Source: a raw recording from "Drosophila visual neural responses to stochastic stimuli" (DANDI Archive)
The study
The authors alter ion channel expression in single cell types of the fruit fly motion-detection circuit and ask how the timing of excitatory and inhibitory inputs relates to the speed tuning of motion detection. The direction-selective cells are T4 (light edges) and T5 (dark edges); the amacrine cell CT1 is an inhibitory input to T4.

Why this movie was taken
It is one of many recordings made to measure responses of individual cell types to visual stimuli. This is a control female with no manipulation listed; other flies carry, for example, cacophony calcium channel RNAi in CT1. CT1 expresses GCaMP6f (brighter when calcium rises), imaged by two-photon microscopy (930 nm) in the optic lobe of a living fly. The label mentions the lobula, but the exact region in view is not certain. One fluorescence panel; 195 frames, about 0.31 s apart, 0 to 59.69 s, each averaging 4 raw frames (13 Hz assumed; the series header says 3 Hz), so fast changes are blurred. The clip is an excerpt from mid-recording; stimulus times and scale are not stored. Stored frames appear already motion-corrected, so black margins and jumps can occur; stripes or uniform flicker are probably stray stimulus light. Contrast is fixed; bleaching is uncorrected.

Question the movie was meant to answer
Does calcium in CT1 change during a session with visual stimuli, and if so where and when?

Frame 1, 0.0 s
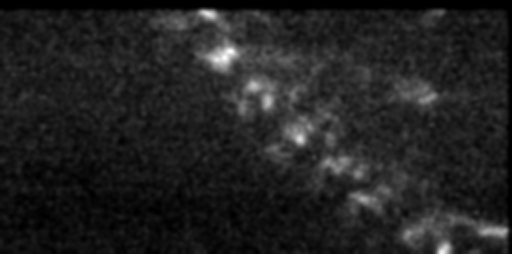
CT1 is a single giant GABAergic amacrine cell in each optic lobe that sends a terminal into nearly every column of two layers, medulla M10 and lobula Lo1, where T4 and T5 have their dendrites. Earlier work showed that these terminals are electrically almost isolated from each other, so each behaves like a small local unit: it takes columnar input (largely from Mi1 in the medulla, Tm1 and Tm9 in the lobula), lets calcium in through voltage-gated channels such as cacophony, and releases inhibition onto the neighbouring motion detector. The timing of that calcium helps set when T4 is inhibited relative to its excitation, and so which speeds it prefers. This control fly shows the unaltered signal.

Here CT1's arbor appears as a diagonal row of separate bright clusters, roughly one after another, which fits a layer of columnar terminals cut in cross-section; whether it is Lo1 or M10 is uncertain. A few patches off the row are probably other CT1 branches or another part of the neuropil. Terminals differ in GCaMP6f brightness, but one frame cannot separate higher calcium from more indicator or better focus. I take this as a starting level, not necessarily rest, since the clip begins mid-session.

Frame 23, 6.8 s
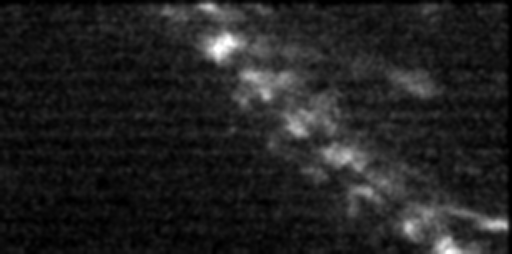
CT1's terminals probably gain calcium together around 5 s. The columnar clusters sit lower at 3.7 and again at 4.6 to 4.9 s, then brighten as a group by 5.2 to 5.5 s. At 4.9 and 5.5 s nearly the same depth is in view, yet the row is about a third brighter at the second moment, while the neurite at the far end and the off-row patch change by roughly a tenth or less. After a brief softening the row is high again at 6.8 s. Near-simultaneous change across columns would probably mean shared visual drive rather than spread through CT1, given the isolation of its terminals known from earlier work.

Focus still contributes, because the clusters change in sharpness and outline between frames and the tissue has shifted by 6.8 s. The brightest terminal dips and recovers with the others, so part of its signal is probably calcium and not just abundant indicator. Stripes, probably stray stimulus light, run from 1.8 s to 6.8 s, so a display pattern was probably on for about five seconds; the rise comes about three seconds into it.

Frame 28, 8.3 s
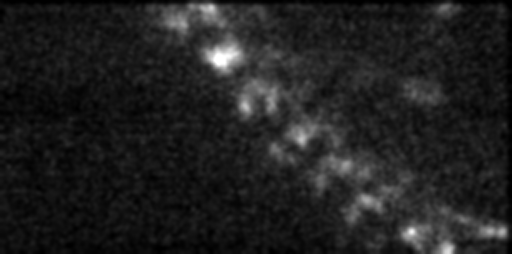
CT1 shows no clear further calcium change here; its terminals are mostly being carried in and out of the imaging plane. The columnar cluster next to the brightest terminal switches between two forms: a broad patch at 6.8 s, a two-pronged arch at 7.1 and 7.4 s, the patch again at 7.7 and 8.0 s, then the arch at 8.3 s. Its neighbours along the row and the separate patch off the row change in step, the latter fading whenever the arch appears. Calcium would brighten or dim a terminal without reversibly redrawing its outline, so two depths of the arbor are probably being sampled as the brain moves, perhaps through muscle contractions in the head.

Averaged over both forms, the row stays near the level it reached between 5 and 7 s, so that gain was probably not just one depth coming into view. The brightest terminal is slightly stronger in the arch form, so depth affects it too. The stripes stop after 6.8 s, probably because the display changed, without a lasting shift in CT1's signal.

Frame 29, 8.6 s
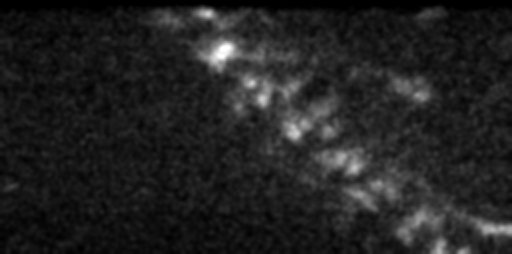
CT1's arbor has moved again relative to the imaging plane, and I still see no calcium response that can be separated from that movement. Within one 0.3 s step, the two-pronged arch next to the brightest terminal gives way to several small spots that match neither the arch nor the earlier broad patch. The next clusters along the row are redrawn too, the off-row patch returns as the arch goes, and the black margin widens, showing a larger realignment shift. Two alternating depths, as I suggested at 8.3 s, is therefore too simple: the brain is probably moving through a range of positions.

At the far end of the row, a short streak now reads as a more continuous process, probably a CT1 branch lying in this plane. In earlier work, thin neurites between CT1 terminals helped explain their electrical isolation, but I cannot tell whether this is one. A small calcium change could be hidden here, since different parts of the arbor are being compared.

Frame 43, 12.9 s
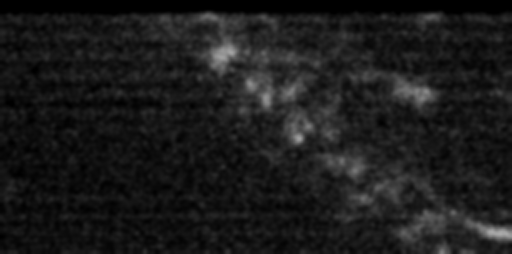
CT1's columnar terminals show a clear joint calcium decrease. Until 12.3 s the clusters are mainly redrawn by movement, with the row holding its level. By 12.6 s every terminal begins to dim, and by 12.9 s the arbor is back close to the plane seen at 8.6 and 10.2 s, with the same paired spots beside the brightest terminal, yet the row is about 40% dimmer than just before. The brightest terminal falls as much as the others, so much of its signal was probably calcium rather than just abundant indicator. No column leads another at this sampling, as expected if many columns lose their drive together.

The off-row patch and the neurite at the far end keep their brightness, which argues against bleaching, a uniform loss of signal or the row simply leaving focus. Stripes, probably stray display light, return at 12.0 s, about ten seconds after they first appeared, and the fall follows within about a second. The display therefore probably triggered it. In earlier work, CT1's lobula terminals raised calcium to dark bars and lowered it to bright ones (PMC8371135), so a pattern that reduces OFF input, for instance from Tm9, could produce such a fall. That is a guess, since the pattern is unknown.

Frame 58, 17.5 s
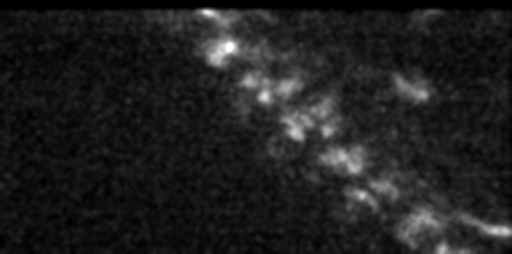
CT1's columnar terminals regain calcium together, in two stages. The fall seen at 12.9 s deepens to about half the earlier level at 13.2 s, then nearly the whole row brightens by 14.5 s. It softens again around 15.1 to 16.0 s and is bright at 17.5 s. Focus still varies, but the paired spots beside the brightest terminal look much the same at 12.9, 13.2 and 17.5 s, only brighter at the end. The neurite barely changes and the off-row patch varies only with depth, so the row's terminals change selectively, and the recovery rules out bleaching as the cause of the dip.

Such a joint rise probably reflects input shared by many columns, letting calcium in through each terminal's own voltage-gated channels. The stripes run without a break from 12.0 to 16.9 s, about as long as the block between 1.8 and 6.8 s. The dip and the first rebound fall inside this block, and the full recovery comes just after it ends, so the terminals probably follow a display epoch. The rebound while the stripes continue suggests a transient response to the pattern's onset plus a smaller lasting reduction. What was shown is unknown, and the stray light gives no sign of a net brighter or darker display.

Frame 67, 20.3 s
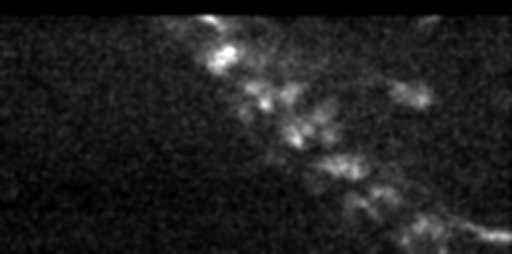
CT1's terminals appear to hold the calcium level they regained by 17.5 s, with no new response across the row while the stripes stay absent. The fair comparison is between moments when the same depth is in view. The paired spots beside the brightest terminal return at 19.1, 19.7 and 20.3 s at roughly their 17.5 s brightness. The recovery therefore looks more like a return to a maintained level than a brief transient, and at this sampling a short response could still be missed.

The larger changes are movement. At 18.5 and 19.4 s the arch-like profile reappears, the off-row patch fades, and the arbor lies displaced within the plane too, so the brain is probably sliding obliquely as a whole. The brightest terminal becomes more compact and intense at 18.5 s, so its brightness depends on depth as well as calcium; the 12.9 s fall is therefore best judged from the whole row at one depth.

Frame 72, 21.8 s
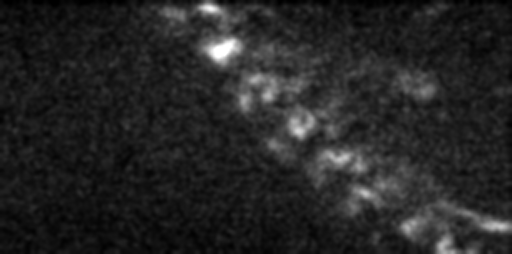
CT1's terminals show no calcium change that stands out from movement. From 20.3 to 21.2 s nearly the same depth stays in view, and the row only softens slightly at 20.6 to 20.9 s before recovering, no more than frame-to-frame variation. This supports a maintained calcium level since 17.5 s.

The brain then slides again, this time slowly enough to follow. At 21.5 s the paired spots beside the brightest terminal are still recognisable, and by 21.8 s they have become the arch. Meanwhile the brightest terminal becomes more intense and compact while the off-row patch fades, the same combination as at 18.5 s, so its gain is probably focus rather than calcium entry.

The next terminal along the row now appears as a ring around a dim core. Possibly CT1's processes surround unlabelled neurites of that column there, such as input axons or T-cell dendrites, but the labelling cannot show this.

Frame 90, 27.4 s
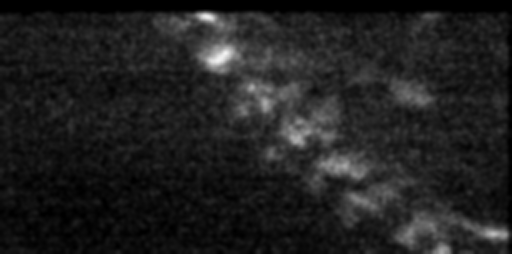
CT1's columnar terminals probably gain calcium together, then lose it over about two and a half seconds. The brain first slides further, leaving the arch in view until about 23.1 s, then settles by 23.7 s at the depth that shows paired spots. The row climbs from 22.8 s to a peak at 24.6 s, about 15% above the level seen at this depth at 21.2 to 21.5 s, so movement alone does not explain it. From there the spots stay recognisable while they and the row fade by about a quarter to 26.8 to 27.4 s. The neurite and the off-row patch change far less, which argues against a general loss of focus or bleaching, although slight drift could contribute.

The stripes return at 22.2 s and stop after 27.1 s, the third such block at ten-second spacing, so both the rise and the decline fall within a probable display epoch. The terminals fell during the previous block and rise in this one. Different patterns may have been shown, or the response may vary with the fly's state. The ring seen at 21.8 s is gone by 22.8 s, so this profile shows only at certain depths.

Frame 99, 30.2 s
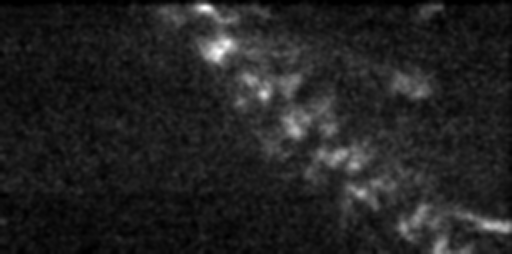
CT1's columnar terminals stay near the level they reached at 27.4 s, with no shared recovery. The paired spots beside the brightest terminal are the fairest comparison: by 30.2 s they are back and more sharply defined than at 27.4 s, but the row as a whole is no brighter. Since better focus does not restore it, defocus alone is a less likely cause of the earlier fade, and a lasting calcium decrease gains some support. Slow bleaching is a weaker explanation, because the off-row patch and neurite, which carry the same indicator, have kept most of their brightness.

The one abrupt change is movement: at 28.9 s the arch appears, the brightest terminal intensifies and the off-row patch fades, all undone by 29.2 s.

The stripes stay absent after 27.1 s, yet the row does not brighten as it did at 17.5 s when the previous block ended. The terminals had risen rather than fallen during this last block, so there may have been no reduction to recover from.

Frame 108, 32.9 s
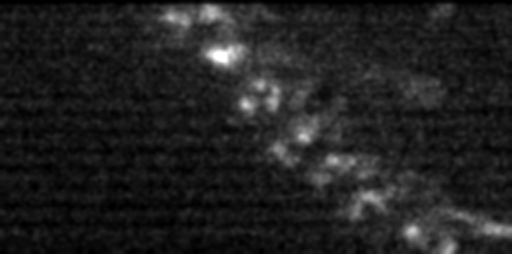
CT1's columnar terminals probably stay at the calcium level reached around 27.4 s, or slightly below; the apparent brightening at 32.9 s is better explained by movement. From 30.8 to 31.4 s the clusters blur as the brain moves, probably during the averaging of raw frames. When the paired spots beside the brightest terminal return at 32.0 s, they and the row are about as bright as at 30.2 s, so no lasting rise or large further fall occurred.

By 32.9 s, one step after 32.6 s, that cluster has become an arch of distinct spots around a dim centre. The brightest terminal grows compact and intense while the off-row patch fades, the combination that marked earlier depth shifts. The spots are probably separate swellings or branches of CT1 within one column, blurred together at other depths.

Stripes return at 32.3 s, again about ten seconds after the previous block began, so a display epoch probably starts here. The row shows no abrupt joint change within the first half second, though a small one could be hidden.

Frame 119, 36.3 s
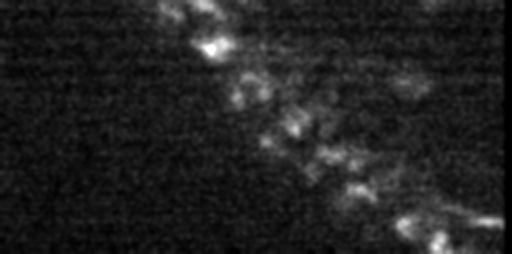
CT1's terminals probably sit at a slightly lower calcium level while the stripes are on, although the brain shifts back and forth repeatedly. The cluster beside the brightest terminal is an arch of spots at 32.9, 35.1 and 36.3 s, but a broader patch with paired spots at 33.5, 34.5 and 35.7 s. At 34.2 s it looks intermediate, supporting a range of depths rather than two fixed ones. The off-row patch strengthens whenever the arch goes, and in-plane displacement accompanies these switches, so the tissue probably moves obliquely, perhaps with muscle contractions.

The arch returns with much the same layout, so its spots are probably stable CT1 swellings or branches. By 36.3 s a faint bridge joins them, suggesting one local arbor.

Averaged over both views, the row is a little under a tenth dimmer than in the four seconds before the stripes. It is lowest at 35.7 s, when the off-row patch is strong, so the plane has not simply lost focus. In the arch view the row recovers to near its 32.9 s level by 36.3 s, so the decrease is shallow and uneven. The stripes run without a break from 32.3 s, and earlier blocks brought a deep fall and then a rise, so CT1's response to display epochs varies.

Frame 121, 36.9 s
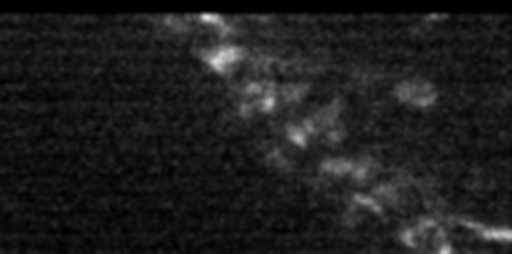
CT1's terminals show no calcium change I can separate from movement as the brain slides back out of the arch view. This time the slide takes at least two steps: by 36.6 s the arch of spots beside the brightest terminal has tightened into a compact group, and by 36.9 s one spot dominates. The brightest terminal becomes broader and less intense while the off-row patch strengthens, the reverse of the change seen when the arch arrives. Opposite changes within about 0.6 s, together with in-plane displacement, fit a depth shift better than a shared fall in calcium, though a small fall could be hidden.

The neurite at the far end stays bright, and its thin extension now appears to reach the last cluster of the row, which shows a ring-like outline. This makes it more likely that the neurite is a CT1 branch serving these terminals, although overlap in depth could mimic a connection.

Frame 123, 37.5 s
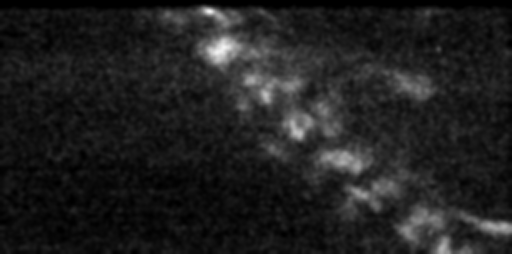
CT1's terminals probably gain calcium together here. The brightest terminal and all the clusters along the row brighten by about 30% from 36.9 to 37.5 s, while the off-row patch stays level and the neurite, if anything, dims slightly. Movement does not easily give this pattern, because an arch-ward slide would raise the brightest terminal at the expense of the off-row patch. The arbor is still shifting: the cluster beside the brightest terminal goes from one dominant spot to two distinct spots, then to a softer group of several, so depth may add to the gain.

The stripes weaken at 37.2 s and are gone by 37.5 s, just as the row rises. As at 17.5 s, the terminals brighten when a block of stripes ends, so they are probably released from a reduction in drive that lasted through the display epoch.

The next terminal along opens by 37.5 s into a ring around a dim core, much like the profile at 21.8 s. Its return suggests a stable feature of this CT1 terminal seen only at certain depths. Unlabelled neurites of the column could fill the core, but that remains a guess.

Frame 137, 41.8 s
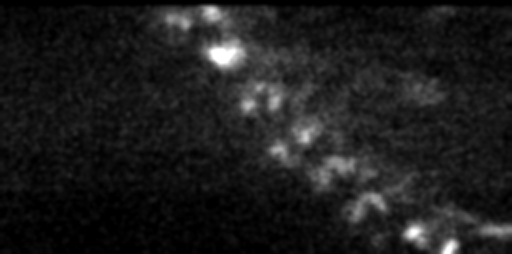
CT1's terminals hold the higher calcium level reached at 37.5 s, so that gain was not a brief flicker. The brain slides toward the arch view at 37.8 to 38.2 s, back by 39.7 s, and into the arch again at 40.3 and 41.8 s. At both depths the row stays about a fifth brighter than during the preceding stripes, with only frame-to-frame variation and no new event, while the stripes remain absent. This resembles the maintained level after the block that ended near 17 s.

At 41.2 s the outlines smear across the row and the spots look dimmer, but the total signal in each cluster is not reduced, and the pattern is sharp again by 41.5 s. Motion within that frame therefore explains it, rather than calcium leaving every terminal.

The ring partly returns at 39.7 s, supporting a stable, depth-specific CT1 profile. By 41.8 s a cluster further along the row also forms an arch around a dim centre. CT1 probably repeats a similar local arbor in successive columns, although differing section planes prevent a firm comparison.

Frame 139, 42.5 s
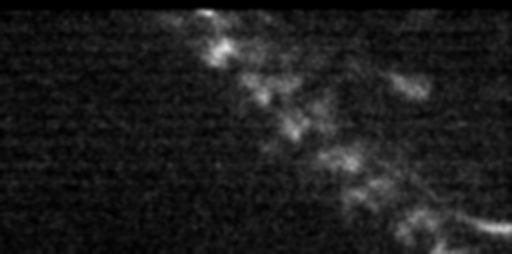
CT1's terminals probably begin to lose calcium together as another depth shift takes place. By 42.5 s the arch beside the brightest terminal is redrawn as a forked cluster, much the same view as at 41.5 s, yet the row is about a fifth dimmer than it was then, while the off-row patch and the neurite change little. A slide alone should return the earlier brightness with the earlier view. Stripes reappear at 42.5 s, ten seconds after the previous block began, so the fall probably starts with a new display epoch, though one frame cannot establish it.

The slide itself shows an informative intermediate step. At 42.2 s the arch is still recognisable, but one of its spots fades more than the others. In the next cluster along, the outlying spot dims while its partner largely holds, and the off-row patch is already strengthening. Such uneven change is better explained by movement than by shared drive.

A thin strand briefly appears between the two spots of that next cluster at 42.2 s, consistent with CT1 swellings joined by fine neurites. At the far end, the last cluster opens around a dim core and the neurite's extension toward it sharpens, modestly supporting a CT1 connection.

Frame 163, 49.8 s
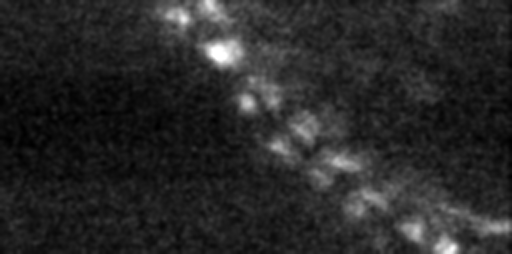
CT1's columnar terminals pass through a joint calcium dip and recover. From 42.5 s the row stays low and reaches its minimum around 44.3 to 44.6 s, about 30% below the level before the stripes, then climbs from about 45.8 s and is back by 47.7 s. The brain keeps sliding throughout, so the comparison must be made view by view. In the arch view the row is low at 44.3 to 44.6 s, brighter at 46.5 s and brighter still at 49.8 s; in the forked view it is low at 42.5 and 44.9 s and brighter at 47.1 to 47.4 s and 49.5 s. The neurite hardly changes, so the dip belongs to the terminals.

The stripes run from 42.5 to 47.4 s, and the dip lies within them. As in the block at 12 to 17 s, calcium falls soon after the stripes begin and starts to recover before they end, which makes a response to the display epoch more likely, though what was shown is unknown.

At 49.8 s the brain has slid fully: the brightest terminal is compact and intense, and the off-row patch nearly gone. Several successive clusters now show a separate spot across a dim gap, all on the same side, supporting a local CT1 arbor repeated column by column.

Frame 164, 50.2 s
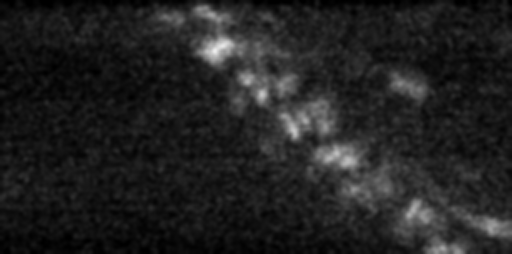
CT1's terminals show no calcium change I can separate from movement, as the brain slides back out of the arch view within one 0.3 s step. The brightest terminal becomes broader and less intense while the off-row patch returns strongly, the pairing seen in earlier reversals. Terminals elsewhere gain and lose signal at once, which a shared change in visual drive would not readily produce.

The separate spots that lined one side of several clusters fade to faint remnants, probably out-of-focus signal or the old depth averaged into this frame. Meanwhile the cluster beside the brightest terminal shows paired spots again, the next one shows a short curved process, and both have softer patches on the opposite side. CT1's layer is therefore probably tilted to the imaging plane, so each slide samples a different part of each column's arbor. That suggests the repeated side spots are one depth level of the terminals, though in-plane displacement could contribute.

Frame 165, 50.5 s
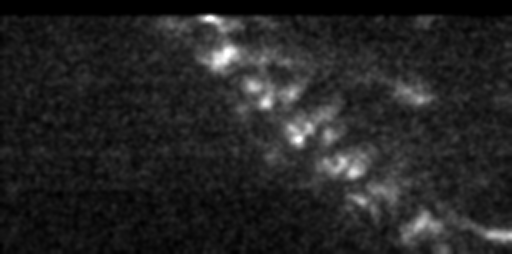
CT1's arbor probably pauses after the slide, and its terminals look brighter mainly because they are sharper. The paired spots beside the brightest terminal stay in place relative to each other but tighten, and the softer patch across from them narrows to a spot. The neurite at the far end also becomes thinner, which fits reduced motion blur or better focus better than calcium entering the columnar terminals alone. A small joint rise could still be hidden.

The faint side remnants weaken as everything else sharpens, so the earlier depth was probably partly averaged into the 50.2 s frame, though one persists. In the next cluster, the short curved process resolves into two arms meeting at a bright spot, and the cluster after that shows a small ring around a dim core. CT1's terminals are therefore probably fine branched arbors with swellings, wrapped around unlabelled processes. In earlier electron microscopy, each CT1 terminal in Lo1 was tightly packed with the terminals of Tm1, Tm2 and Tm9 (PMC6338461), so these could fill the core if this is Lo1.

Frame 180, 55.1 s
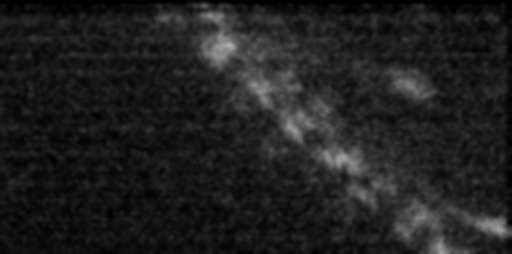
CT1's columnar terminals probably lose a little calcium together by 52.0 to 53.5 s, although the arbor keeps sliding through the imaging plane. The fairest comparison is the arch beside the brightest terminal: its spots occupy similar relative positions at 51.1 and 53.5 s, but they, the brightest terminal and the next clusters are dimmer the second time, by about a tenth. The neurite does not dim with them, and the off-row patch varies with depth. The paired spots are also weaker at 52.0 than at 50.5 s while the neurite stays bright, though softer outlines mean defocus contributes. The stripes return at 52.6 s, on the ten-second cycle, but the decrease is already visible at 52.0 s, so the display cannot have triggered its start. The row stays low once they are on, a shallower change than in the block that began at 42.5 s.

At 54.2 s the paired spots and one arch-side spot appear together, supporting a continuous range of depths. The steep dimming at 55.1 s is less trustworthy: terminals smear into one another and the neurite broadens, while the total signal of the row falls only slightly, so motion or defocus probably dominates.

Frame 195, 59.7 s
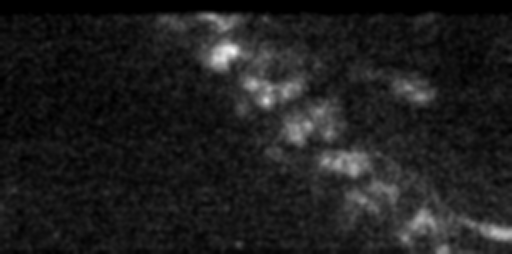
CT1's columnar terminals probably regain calcium together at the very end, after the stripes stop. The recovery from 55.1 to 56.0 s is only sharpness, as the smeared terminals separate again without gaining total signal. A brief rise follows at 56.6 to 56.9 s, while the plane edges toward the arch view, but the row has sunk back by 57.8 s, so it was short-lived and depth may have caused part of it. From 57.8 to 58.8 s nearly the same paired-spot view is held, yet the row brightens by about a quarter, while the neurite changes little and the off-row patch does not gain. The stripes are gone after 57.5 s, so, as near 17 s and 37.5 s, the terminals brighten when a block of stripes ends.

The row is highest at 59.1 to 59.4 s. The off-row patch is slightly weak then and the brightest terminal strong, so a small depth shift probably adds to that peak, but the row is still raised at 59.7 s, back at the paired-spot depth.

Overall, CT1's terminals show modest joint calcium changes, best supported by the dip and recovery between 12.6 and 17.5 s. Several line up with the ten-second cycle of stripes, so they are probably responses to the display, though sign and size vary between epochs.

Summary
CT1 is one giant GABAergic cell with a terminal in nearly every column of medulla M10 and lobula Lo1. Earlier work shows these terminals are strongly compartmentalized (PMC8371135). Each lets calcium in through its own voltage-gated channels and inhibits nearby motion detectors locally. Here the terminals form a diagonal row of clusters that stay fluorescent throughout, with no spreading calcium event.

The clearest shared change is a fall by about half between 12.3 and 13.2 s, with recovery by 14.5 to 17.5 s. A rise peaks at 24.6 s and fades by 27 s. The row is lower at 33 to 37 s, with a step up at 37.5 s, and dips by about 30% at 44 to 45 s. Smaller changes are a rise near 5 s, a decline from about 52 s and a recovery after 57.8 s. Meanwhile the brain repeatedly slides, probably obliquely, so different depths of the arbor enter the plane as arch and forked views.

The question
Calcium in CT1 does change, in all the columnar terminals followed here together, while the neurite and off-row patch hardly follow. Bleaching cannot explain it, since the signal recovers, and the changes survive comparison at matched depth. The "when" is partly answered. Stray-light stripes come in six blocks of about 5 s, every 10.2 s at the assumed frame rate (starting at 1.8, 12.0, 22.2, 32.3, 42.5 and 52.6 s), so they probably mark display epochs. The row is on average 9% dimmer during the stripes. Responses differ: the row falls in the second and fifth blocks, rises in the third, is mildly low in the fourth, and changes gradually or late in the others. Its decline near 52 s even starts before the last block. With six epochs and unknown patterns, the link is probable, not proven. A cacophony-RNAi fly with stripes on a similar cycle brightens during them, while another control shows little average difference. Single-column responses cannot be excluded, averaging could hide brief ones, and the region, Lo1 or M10, stays uncertain.

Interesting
First, terminals in several columns fall and recover together, often at the start or end of a stripe block. Given their compartmentalization, this probably means shared visual input rather than spread through CT1; in earlier work, lobula CT1 terminals raised calcium to dark bars and lowered it to bright ones (PMC8371135). I am fairly confident of the joint changes, less so of the cause. Recorded stimulus times, repeats of each pattern and tracked fly movement would separate visual drive from behavioural state.

Second, CT1's terminals contain several swellings, sometimes arranged as an arch or ring around a dim core (21.8, 32.9, 37.5 s), and parts of this layout recur across columns. In Lo1, each CT1 terminal is packed with Tm1, Tm2 and Tm9 terminals (PMC6338461), which could fill the core. I am fairly confident that the profiles recur, but the contents of the core are a guess. Co-labelling Tm9, Mi1, T4 or T5 would show them.

Third, the neurite keeps its brightness while terminals dim, even when the same depth is in view. It may lack the calcium channels or inputs that terminals have. Confidence is moderate to low, since it is one process with a signal that may be mostly baseline. Tagged cacophony and ratiometric imaging of both compartments, with and without cacophony RNAi, would test this.

